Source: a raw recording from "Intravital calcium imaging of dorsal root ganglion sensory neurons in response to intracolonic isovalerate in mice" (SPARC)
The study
The authors image the exposed L6 dorsal root ganglion of live, isoflurane-anaesthetised NaV1.8-GCaMP6s mice by confocal microscopy while isovalerate (200 μM) is given into the colon through a rectal catheter. In a separate group, alosetron, a 5-HT3 receptor antagonist, is given 10 minutes before isovalerate, to test whether serotonin signalling is involved. Both sexes were used.

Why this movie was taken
It is one of many raw recordings collected to compare sensory neuron activity at baseline and after isovalerate, with or without alosetron. This mouse is in the alosetron plus isovalerate group. Grey is GCaMP6s in NaV1.8 neurons, brighter when calcium rises. Single panel, 248 frames from 0 to about 251 s (about 1 frame per second), 1.66 µm per pixel. The enema time, and which protocol step this file covers, are not recorded, so it may or may not include drug delivery. Images are lightly smoothed, gamma 0.7, with one contrast for the whole movie, set separately for each movie, so brightness cannot be compared between movies. Movement is not corrected. The recording was not chosen for what it shows and may be uneventful.

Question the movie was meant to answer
Does calcium in the ganglion's sensory neurons change during this recording, and if so in which cells and when?

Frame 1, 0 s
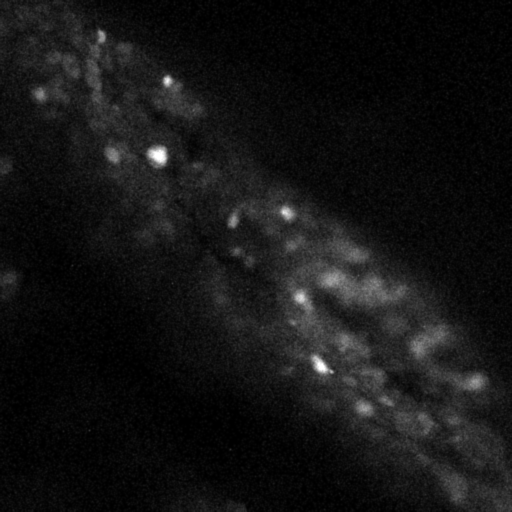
The L6 dorsal root ganglion holds the cell bodies of sensory neurons, each with one branch to the periphery and one to the spinal cord. Only a minority at this level serve the colon (under 10% in mouse, PMC6513768), and the rest supply other organs, skin and muscle. NaV1.8 marks mostly nociceptors and other small- to medium-diameter afferents, so GCaMP6s reports on these while unlabelled neurons stay dark. Spikes from the periphery can invade the soma and open voltage-gated calcium channels, giving a transient that rises quickly and decays over seconds.

In other work, isovalerate, a microbial fatty acid, makes enterochromaffin cells release serotonin, which excites nearby afferent endings through 5-HT3 receptors. Alosetron should block that step, though whether either drug is acting during this file is unknown.

At the start, most labelled somata in the oblique strip of ganglion are dim, as expected of resting neurons, while a few scattered ones, including a rounded cell, a smaller elongated one and a small crescent-shaped one at the upper edge, are brighter. They could be firing, holding high resting calcium after damage, or simply expressing more sensor; one frame cannot separate these. The broad, hazy patches are probably out-of-focus somata or fibres. Rise and decay in individual cells will be the test of activity.

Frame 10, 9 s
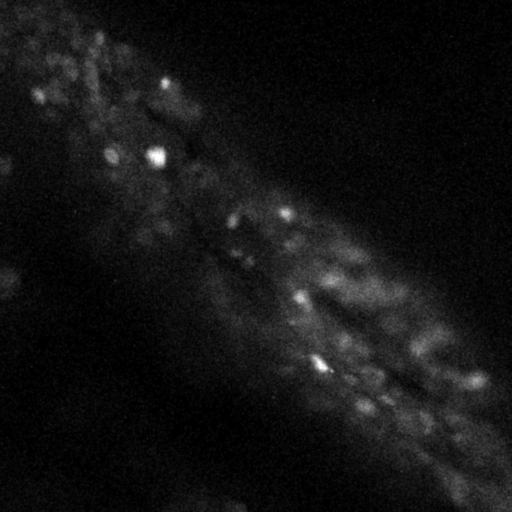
One small neuron at the upper edge of the ganglion, the crescent-shaped cell, probably fires during these nine seconds. It is already raised at 0 s, dips at 1 s, nearly doubles its starting signal by 3-4 s and then falls to about a third of that peak by 9 s. The dim somata around it hold steady, and the tissue moves by only a micron or two with each breath, much less than a cell width. A rise within two seconds followed by a fall over several fits a burst of spikes opening calcium channels in the soma, with calcium then being cleared. Its crescent outline probably means that the sensor fills only the cytoplasm on one side of the nucleus in this plane.

A dimmer round soma, between the crescent and the rounded cell, roughly doubles from 2 to 5 s and partly fades by 7 s, so a second afferent may be firing more weakly on its own schedule.

The rounded and elongated cells stay bright throughout. A single burst just before the recording would normally fade over a few seconds, so sustained firing, high resting calcium or strong sensor expression are more likely. No group of cells brightens together, so there is no sign of a shared afferent response yet.

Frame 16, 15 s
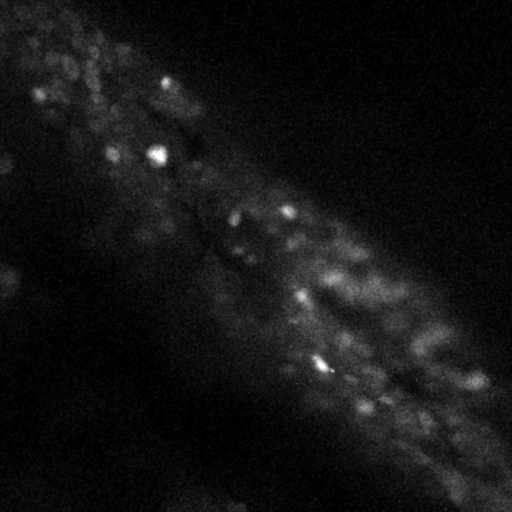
The crescent-shaped neuron at the upper edge completes its return to rest between 9 and 15 s, as expected when spikes stop and pumps and exchangers clear calcium from the soma. It is still raised at 9-10 s, only slightly so at 11-12 s, and level with its surroundings by 15 s. The dimmer round soma between it and the rounded cell also falls back, from a small peak at 9-10 s to baseline by 14 s. No labelled neuron starts a large new transient.

The rounded cell and the elongated one have now stayed bright for 15 s without a clear dip. Occasional bursts should leave gaps in the signal, so steady high calcium or strong sensor expression is more likely. Regular firing is still possible, because GCaMP6s is slow enough to blur closely spaced spikes into a plateau, and the brightest parts of both cells reach the top of the display range, which could hide small changes.

The two cells that settle here are near each other but did not peak together, so the visible NaV1.8 afferents give no sign of a shared response to a stimulus.

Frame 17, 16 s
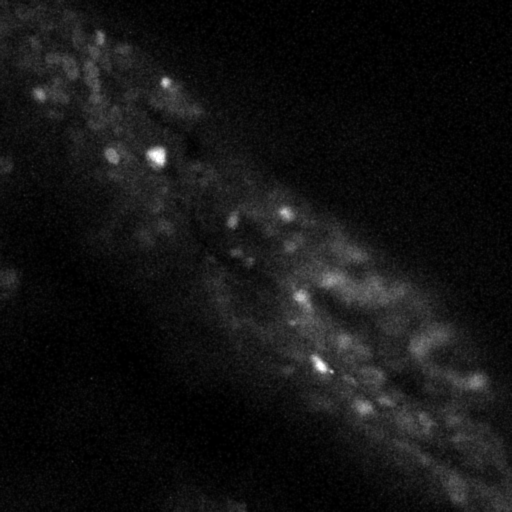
The small crescent-shaped neuron at the upper edge of the ganglion has begun to fire again. It was level with its surroundings at 15 s and is more than twice as bright at 16 s, while the dim somata next to it keep the same position and brightness. A one-second rise confined to a single cell fits spikes invading the soma and opening calcium channels, and this is the second such rise in the same place, after the one that peaked around 3-4 s. A decay over the next few seconds would complete the picture, whereas an abrupt loss would point to focus.

Breathing slides the neurons in the middle of the ganglion together by a fraction of a cell width, but a shift that small does not explain a doubling in one cell only. The rounded and elongated cells stay bright. The crescent fires alone, which looks more like sporadic activity than a shared response.

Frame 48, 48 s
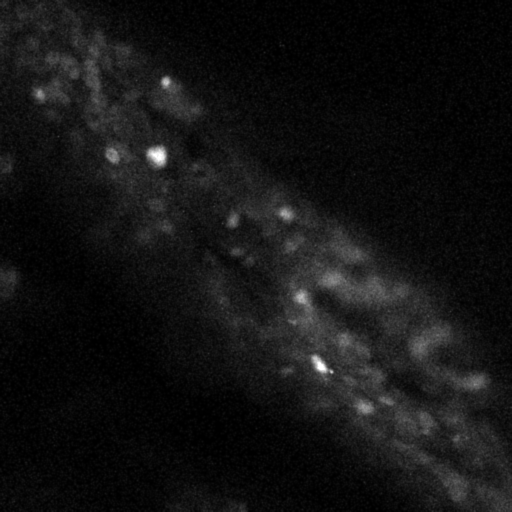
The crescent-shaped neuron at the upper edge fires a clear burst and then returns to rest. Its signal peaks at 18 s at about five times its resting level, falls with a time constant near 2 s and is almost at baseline by 22-24 s, as expected when calcium is pumped out and GCaMP6s releases it. A smaller rise, to about twice rest, follows at 28-30 s, and the cell is then quiet through 48 s. Fast rises with slower decays, repeated in one cell while its neighbours hold still, make firing much more likely than focus.

Other neurons at the upper end are active more weakly. The dimmer round soma between the crescent and the rounded cell rises irregularly, most strongly at 28-29 s, and a small soma at the far upper end nearly doubles for about three seconds around 21 s. A bright soma just below that one does the reverse: it loses about a third of its signal by 22 s and stays low until about 45 s, though its immediate neighbours do not. A pause in ongoing firing could do this, but so could a local focus change.

The rounded and elongated cells stay bright. These cells do not rise together, so no group of NaV1.8 afferents is recruited, and without the enema time this pattern cannot be credited to either drug.

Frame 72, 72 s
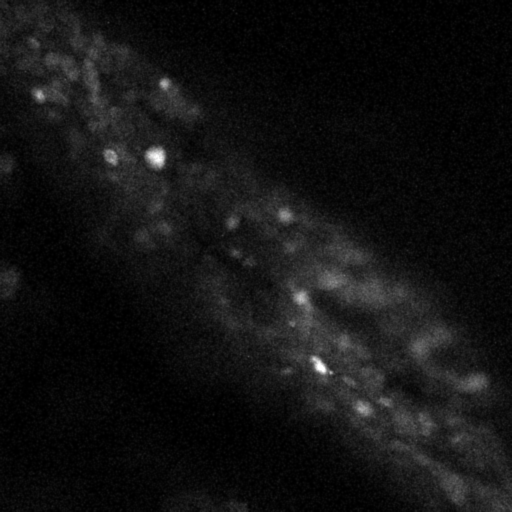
Another small neuron fires, this time the dim soma between the upper somata and the paler neuron beside the rounded cell. At 64 s its signal nearly doubles within one second, then decays with a time constant near 3 s and is almost at rest by 68-70 s. Its neighbours keep their brightness, so a brief burst of spikes, with calcium entering the soma and then being cleared, fits better than a focus change. A faint profile just below the rounded cell also gains about half its brightness at 66-69 s, which I hold less firmly because it is so dim beside a very bright cell.

At the far upper end, the bright soma that had been low recovers and is strongest around 60 s. This slow rise and fall, without the sharp onset of a burst, could be changing tonic firing or slow drift.

Around 68-72 s the tissue shifts by about 2 µm, and the hazy patches along the upper edge of the lower ganglion are dimmer afterwards. They dim together and gradually, which fits drift through focus rather than calcium. The rounded and elongated cells stay bright, and the crescent at the upper edge is quiet. NaV1.8 afferents are still firing one by one, without shared recruitment.

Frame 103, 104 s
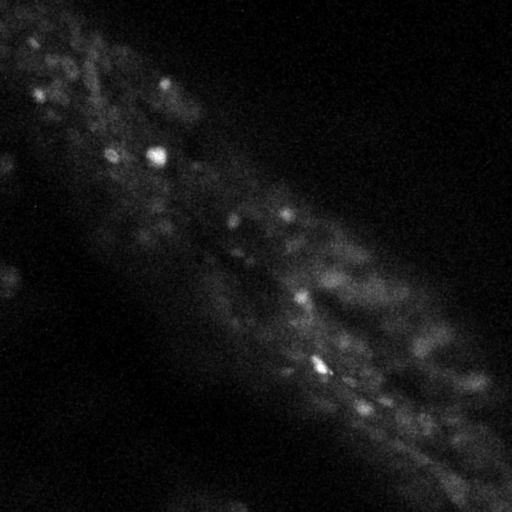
Sporadic firing now reaches several scattered neurons, in both halves of the ganglion. The dim soma above the paler neuron fires again at 79 s, nearly doubling and decaying over about 2 s. A neuron nearer the upper edge fires two closely spaced bursts at 82 and 84 s, each more than doubling its signal. In the lower ganglion, well beyond the elongated cell, a small soma brightens by about half at 81 s and then to nearly three times rest at 91 s, decaying with a time constant near 2 s.

The small soma at the far upper end gives the largest response here: it begins to rise around 91-95 s, reaches about four times rest at 96 s, and is still somewhat raised at 104 s. Its slower decay suggests repeated spikes or slower calcium clearance in this cell.

Each rise is sharp and confined to one soma while its surroundings stay steady, so calcium entry explains these events better than focus. Three of these cells fire between 79 and 85 s, but they lie far apart and peak seconds apart. A loose shared drive is possible, yet coincidence among independently firing afferents would look the same. The rounded and elongated cells stay bright without bursts.

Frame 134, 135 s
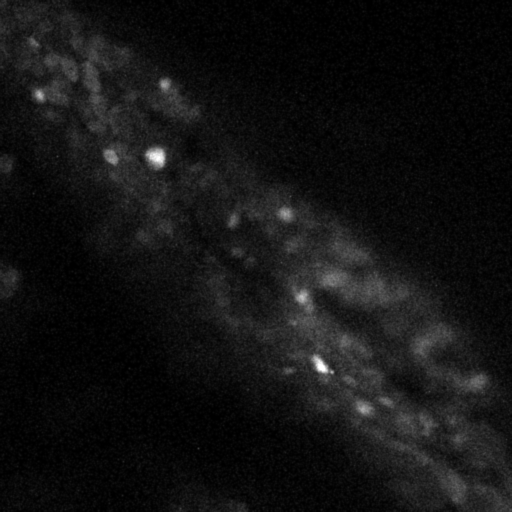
The ganglion goes through a quieter half minute from 104 to 135 s, with only small isolated rises. The small soma at the far upper end finishes clearing calcium by about 110 s, then rises briefly at 112 s to a little under twice its level just before, fading over about five seconds. It rises slightly again around 134 s. These repeat the earlier pattern at lower amplitude and fit short bursts in one intermittently firing afferent.

The bright soma just below it climbs slowly over this interval and is strongest around 130 s. Such a slow change, out of step with the cell above, could reflect changing tonic firing, but its lack of sharp onsets leaves drift open. The dim round soma near the upper edge flickers at about 109, 129 and 134 s.

The crescent at the upper edge and the lower ganglion show no clear transient. The rounded and elongated cells stay bright, now for 135 s. The elongated one, with a tiny bright spot at its tip, might even be autofluorescent material or a damaged cell. No NaV1.8 afferents are recruited together, and the neurons that were firing one by one are now mostly at rest.

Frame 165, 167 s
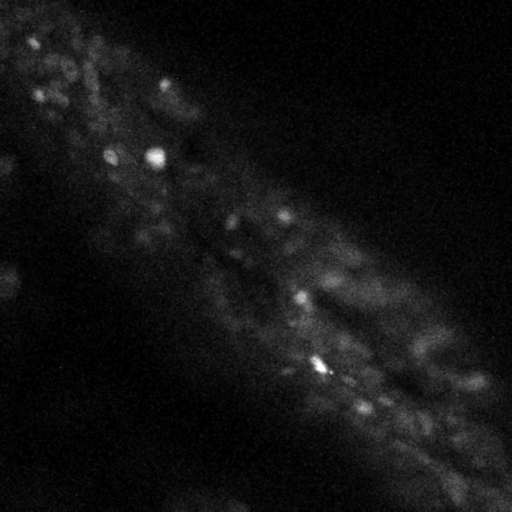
The small neuron at the far upper end of the ganglion enters its longest active episode. It is near rest at 149 s, jumps at 150 s, reaches more than four times rest by 151-152 s, holds a plateau to about 162 s and is still well raised at 167 s. The abrupt onset fits the start of firing, and the plateau, which wavers slightly, needs repeated spikes rather than one brief burst. From 162 s it falls by nearly half in about four seconds, as expected once firing slows and calcium is cleared. The bright soma just below it shows no matching rise, so a shared focus shift is unlikely. This is the cell that fired around 96 s.

Two other neurons fire independently. The dim soma above the paler neuron gives its third burst at 146-147 s, again decaying over about 2 s. In the lower ganglion, a faint elongated profile below the elongated bright cell rises by about 60% at 153-155 s and more than doubles at 163 s, fading within about three seconds.

The rounded and elongated cells stay bright. Three separate afferents are active at different times, so this looks like sporadic firing, which cannot be linked to isovalerate or alosetron.

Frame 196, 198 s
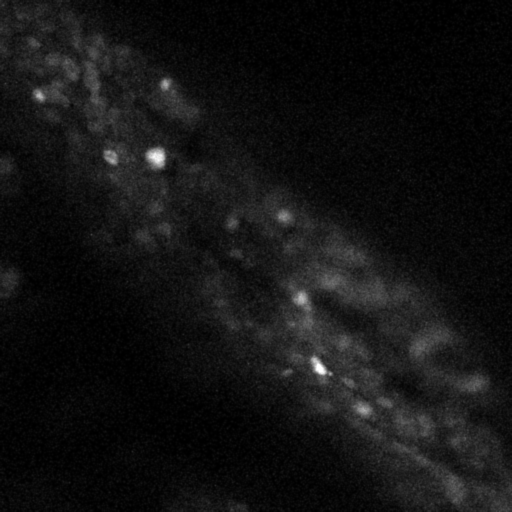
The small neuron at the far upper end of the ganglion clears its calcium, with one interruption. Its signal falls steadily from 167 s and is low by 180 s, so the decay takes several times longer than the 1.5-3 s seen in the other neurons. Spikes continuing at a falling rate, or slower clearance in this cell, would both do that. A second, smaller burst lifts it again at 185 s, and it is close to rest by 198 s. The bright soma just below follows its own slow fluctuations, so the decay is not a change of focus at that end.

A new neuron fires at the lowest end of the ganglion, where a soma at the end of a thin strand triples its signal at 185-187 s and is back near rest by about 190 s. The sharp onset and decay near 1.5 s in a single cell fit a brief burst. The faint profile below the elongated cell also rises for a second or two at 178 s.

The rounded and elongated cells stay bright, still without visible bursts. The far-upper and the lowest cell are active at about the same time, around 185 s, but two neurons at opposite ends of the ganglion are not a shared response to colonic stimulation.

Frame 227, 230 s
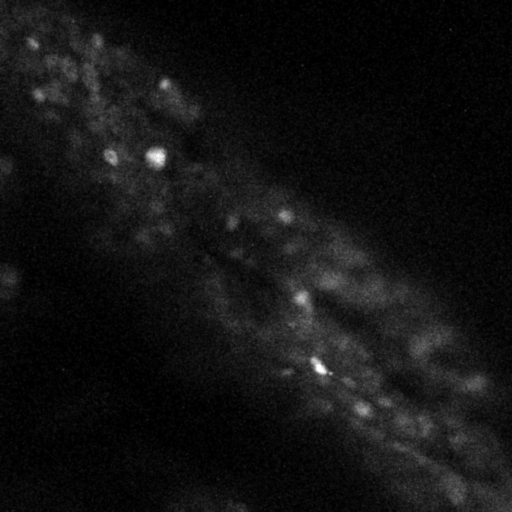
The small neuron at the far upper end of the ganglion fires again. It is near rest from 198 s to about 214 s, rises to two peaks at about 219 and 226 s and is already falling at 230 s. Repeated episodes at irregular intervals, each in the same place and without a matching change in the soma below, fit an afferent firing intermittent bursts. Such spacing suits spontaneous activity as well as a stimulus.

The second active cell here is the crescent-shaped neuron at the upper edge, firing for the first time since about 30 s. It rises to more than twice rest at 221-224 s, settles, and is rising again at 229-230 s, at the same site within about 2 µm. Nearly 200 s of silence between bursts shows how widely spaced activity can be in one afferent, so cells that look inactive in a four-minute recording need not be silent.

The rounded and elongated cells stay bright without bursts, and the lower ganglion shows no clear transient. Two neurons are active in overlapping seconds, but their peaks differ. This is not broad afferent recruitment, and with no known enema time neither can be linked to isovalerate.

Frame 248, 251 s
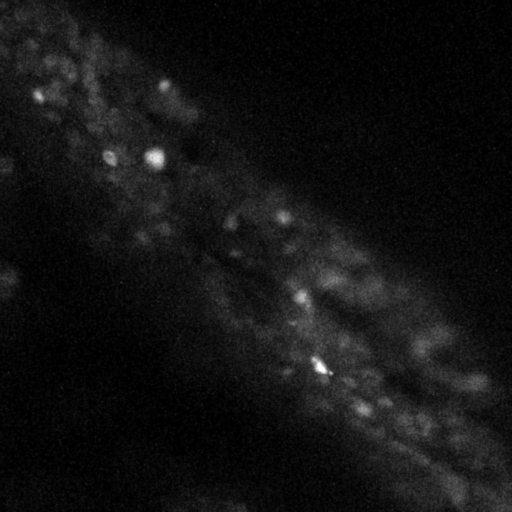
The crescent-shaped neuron at the upper edge completes another burst: its signal climbs to nearly five times rest at 231-232 s and then decays with a time constant near 1.6 s, reaching near-rest levels by about 240 s. The far-upper neuron fades over the same seconds and is at rest by about 240 s. Calcium clearance after firing explains both. The bright soma just below the far-upper cell brightens from 230 to 251 s, but it has fluctuated slowly on its own all along, so it is a poor guide to focus.

A further neuron, right beside that bright soma, fires at 241-242 s. It starts to rise at 238 s, roughly doubles, and is nearly back by 247 s.

The elongated cell ends as bright as it began, probably from strong expression, chronically high calcium or autofluorescence. The rounded cell has lost nearly a fifth of its signal, gradually, which fits bleaching, drift or slowly falling calcium better than bursts.

Over 251 s, then, about ten NaV1.8 afferents fire sporadically, mostly alone, with at most three active in the same second. There is no shared recruitment. Without the enema time, neither the firing nor the lack of a common response can be credited to isovalerate or alosetron.

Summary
NaV1.8 afferents carry mainly nociceptive signals through the ganglion. When spikes invade a soma, calcium enters through voltage-gated channels and GCaMP6s brightens, then fades as calcium is cleared. Over 251 s about ten of the hundred or more labelled profiles showed this cycle; the rest stayed at rest. The crescent-shaped cell at the upper edge fired at 0-9, 16-21, 28-30, 221-224 and 229-235 s. A small neuron at the far upper end fired around 21, 91-104, 112, 150-180, 185 and 216-230 s. A dim soma above the paler neuron fired at 64, 79 and 146 s, and others fired once or twice: one nearer the upper edge (82-85 s), three in the lower ganglion (81 and 91 s; 153, 163 and 178 s; 185-187 s) and one near the bright far-upper soma (241 s). Most of these transients rose within one to three seconds and decayed with time constants of about 1.5-3 s while neighbours held steady. The rounded and elongated cells stayed bright without bursts, perhaps from strong expression, chronically high calcium or, for the elongated one, autofluorescence.

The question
Yes: calcium changes clearly in several individual neurons, in both halves of the ganglion and throughout the recording. Focus is an unlikely cause, because the rises are sharp, confined to single somata and repeated at the same sites, and at least four of these cells also fire in another recording of this ganglion. Activity is loosely denser at 79-104 s and sparser at 104-140 s, but at most three cells are active in the same second, so there is no synchronous recruitment. The movie cannot test isovalerate or alosetron: the enema time is unknown, colonic afferents are not identified, and under 10% of L6 neurons serve the colorectum (PMC6513768). Sporadic firing without a stimulus is a sufficient explanation: about 4% of neurons in the L4 ganglion show spontaneous transients under anaesthesia and 14% in awake mice in other work (PMC6625980).

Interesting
1. The far-upper neuron stays raised for over 15 s and decays over roughly 9 s, against 1.5-3 s in other cells. It may fire long trains that slow down gradually, or clear calcium more slowly. I am confident of the different time course, not its cause. Faster imaging with nerve stimulation at known spike counts would separate the two, and blocking its nerve would show whether spikes start peripherally.

2. Three scattered neurons fired between 79 and 85 s (the soma above the paler neuron, one near the upper edge and one in the lower ganglion). A brief common input, such as gut or bladder movement, could do this, but so could chance; confidence is low. Recording colonic pressure and tracing colonic afferents with a retrograde dye would test it.

3. Bright and hazy cells along the upper edge lose about half their signal over the movie, much of it before 70 s, while the elongated cell is steady and the paler neuron brightens slightly. Bleaching alone should dim all cells alike, so slow drift or tilt through focus is more likely than recovery from earlier calcium entry. The brightest parts of the elongated and rounded cells are clipped, which may hide some loss. A calcium-insensitive marker and multi-plane imaging would test this.

